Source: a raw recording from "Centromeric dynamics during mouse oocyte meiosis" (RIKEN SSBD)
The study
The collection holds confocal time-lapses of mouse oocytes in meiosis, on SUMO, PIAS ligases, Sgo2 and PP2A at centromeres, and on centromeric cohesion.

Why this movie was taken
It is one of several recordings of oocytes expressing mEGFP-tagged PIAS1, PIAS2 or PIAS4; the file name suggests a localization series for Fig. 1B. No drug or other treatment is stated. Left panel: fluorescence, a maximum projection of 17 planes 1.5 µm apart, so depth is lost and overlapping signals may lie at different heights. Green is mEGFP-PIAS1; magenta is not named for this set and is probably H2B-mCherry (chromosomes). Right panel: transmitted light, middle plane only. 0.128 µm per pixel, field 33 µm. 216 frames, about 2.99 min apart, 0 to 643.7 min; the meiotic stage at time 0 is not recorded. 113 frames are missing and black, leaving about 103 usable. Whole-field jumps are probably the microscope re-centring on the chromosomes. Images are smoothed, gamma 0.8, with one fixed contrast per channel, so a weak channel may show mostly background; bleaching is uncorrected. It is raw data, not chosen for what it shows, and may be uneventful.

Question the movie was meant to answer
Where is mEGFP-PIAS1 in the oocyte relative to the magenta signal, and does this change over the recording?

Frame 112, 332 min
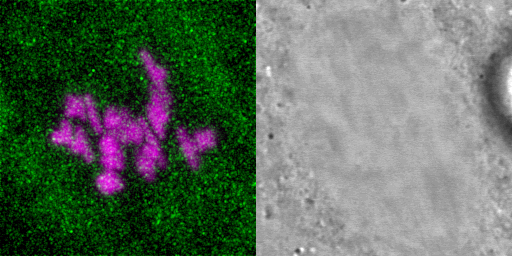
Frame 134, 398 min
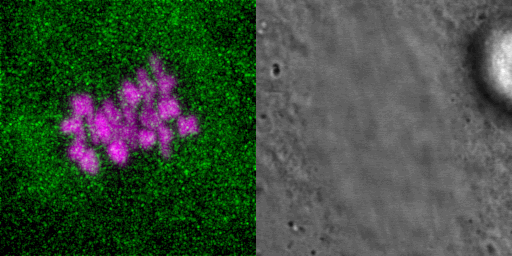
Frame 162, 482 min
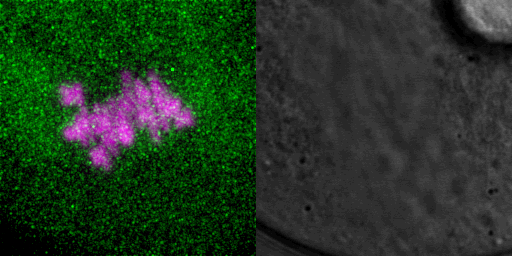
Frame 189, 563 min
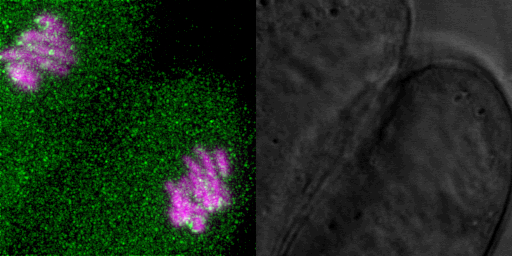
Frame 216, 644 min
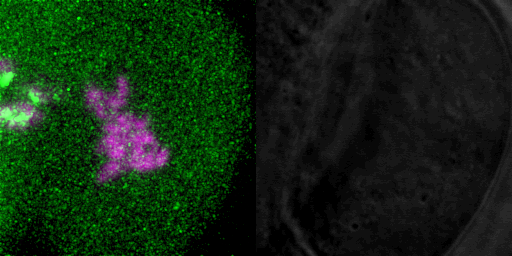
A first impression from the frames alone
The two products of one division part ways: PIAS1 leaves one chromosome set and becomes intense on the other. Seen: foci on the followed set fade by 629 min and are gone by 638-644 min, while the other set carries intense patches at 620, 638 and 644 min. A second oocyte showed the same asymmetry, with a clear small polar body losing the signal. Inference: the egg may maintain binding through CDK1 reactivation, SUMO conjugation or protein supply, while the polar body loses it. This could be an early molecular difference between the egg and polar body. Which set belongs to the egg is not certain, and the bright set is only partly in view.

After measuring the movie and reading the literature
Egg chromosomes gain PIAS1 while polar body's lose it
In two of two mouse oocytes that could be followed, PIAS1, an enzyme that attaches SUMO tags to proteins, first sat about equally on both chromosome sets after division, then became strong on the set assigned to the egg and vanished from the set assigned to the polar body.

What could not be tested comes first: no movie has mEGFP alone, a viability dye, or a CDK1 or SUMO reporter, and the probable source paper (Ding et al. 2018) could not be opened. The cause, the specificity for PIAS1, and whether the source already shows this are therefore open.

When a mouse oocyte completes meiosis I, half its chromosomes go to the egg and half to a small polar body. The first reader saw PIAS1, a SUMO ligase, fade from one set while the other became intense. This holds in 2 of 2 oocytes that can be judged; both sets are side by side in only one.

That one is PIAS1 L11, where the small polar body is obvious. Comparing only pixels of equal magenta brightness, polar body and egg sets read 48 and 47 at 553 min, 45 and 92 at 568, 25 and 96 at 580, and 8 and 180 at 616, when the polar body set is within the range of plain cytoplasm. At 541 min the polar body set was the brighter (55 against 41), though the egg set may then have lain partly outside the stack. Gain in one and loss in the other begin 30-40 min after anaphase onset.

In the main movie both sets gain foci after separation (87 and 85 at frame 189, or 87 and 74 when magenta is matched). The followed set peaks at 102-104, then falls to cytoplasmic level by frames 214-216. The other set, seen only as a fragment at the edge, reads 184-198 and saturates. The followed compartment has an edge radius of 17-24 µm against 34-37 µm for the undivided oocyte, so it is probably a large polar body. This is inference.

Could the projection have made it? A maximum projection hides depth, and half the frames are missing. But magenta matching, shifted-mask nulls and the rise in the egg set argue against depth or bleaching. Against a purely local loss in the main movie, integrated magenta also fell 40% while green fell 78%, so some shrinkage or focal loss adds to it.

Lower supply is not excluded: L11's polar body cytoplasm is dimmer, the main one's constant. Deterioration of the polar body is not excluded either. CDK1 or SUMO control is a hypothesis.

The nearest paper opened, PMC12436617, reports second-hand that PIAS and SUMO are needed for pericentromeric cohesin maintenance after anaphase I. The opposite fates of the two sets, and their timing, were not found in the passages read. Following both sets at full depth with those reporters would decide the cause.

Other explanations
1. Depth, projection, edge or bleaching artefact. For: maximum projection of 25 µm, stage re-centring, fixed contrast, uncorrected bleaching. Against: matched-magenta pixels still differ 2-fold at 568 min and over 20-fold at 616 min in L11, where the order at 541 min was the opposite; egg green rises, which bleaching cannot do. About 4%.
2. Less PIAS1 supply in the polar body. For: L11 polar body cytoplasm is dimmer, about 4-5 vs 11, though a thin cell also looks dimmer in projection. Against: main cytoplasm stays 42-45 while foci vanish, but that signal may include autofluorescence. About 20% as sole cause.
3. Polar body deterioration or light damage. For: polar bodies are short-lived (established knowledge); magenta area shrinks 106 to 79 µm² and integrated magenta falls 40% in main. Against: cytoplasmic signal kept, outline smooth. About 25%; no viability dye.
4. In main, bright set in the polar body and faded set in the egg. Against: radii and L11. About 15%.
5. Fusion or overexpression artefact. Not testable here. About 10%.

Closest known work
Nearest paper opened: PMC12436617 (passages). Same: mouse oocyte, meiosis I-II transition; reports second-hand that PIAS/SUMO is needed after anaphase I, and says residual cyclin B1-Cdk1 activity remains to be tested. Different: no PIAS1 imaging and no egg/polar body comparison in the passages read. What is left as new against it: the opposite fate of PIAS1 on the two sets and its timing.
Ding et al. 2018 (no PMC copy found, not opened): probably the true nearest, could already show this.
PMC11496499 (opened, passages): SUMO-2/3 and Aurora-B SUMOylation in mouse oocytes; no PIAS hit and no polar body versus egg chromosome comparison in passages read.
PMC8629431 (opened, passages): meiosis I-II chromosome conversion; no SUMO or PIAS hit.
PMC11442388 (opened, passages): Aurora B/C relocation in meiosis II; polar body used for timing in passages read.
PMC6168559 (opened, passages): Cdk1 inactivation and polar body formation; no chromosome-bound divergence in passages read.
PMC8013787, PMC7617652 (opened, passages): cohesin protection; no SUMO or PIAS text returned.
PMC6679583, PMC5222697 (abstracts only): C. elegans SUMO/PIAS in oocyte meiosis.

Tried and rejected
Main movie alone for the bright set: only edge slivers, so quantities rest on L11. PIAS2 and PIAS4 as specificity controls: PIAS4 L8 sets are alike at its last frame (20 vs 23), but about when L11 only begins to diverge; PIAS2 L3 is covered by membrane signal. Neither tests specificity. Circle fits on L11 were poor (residual up to 26 px), so its compartments are assigned by eye. Focal loss was tested with magenta-matched pixels and shifted-mask nulls: the divergence survives; exact early equality in main does not fully (87 vs 74 at f189). Whole-cell loss of green rejected for main. Five of five movies and ten searches used.

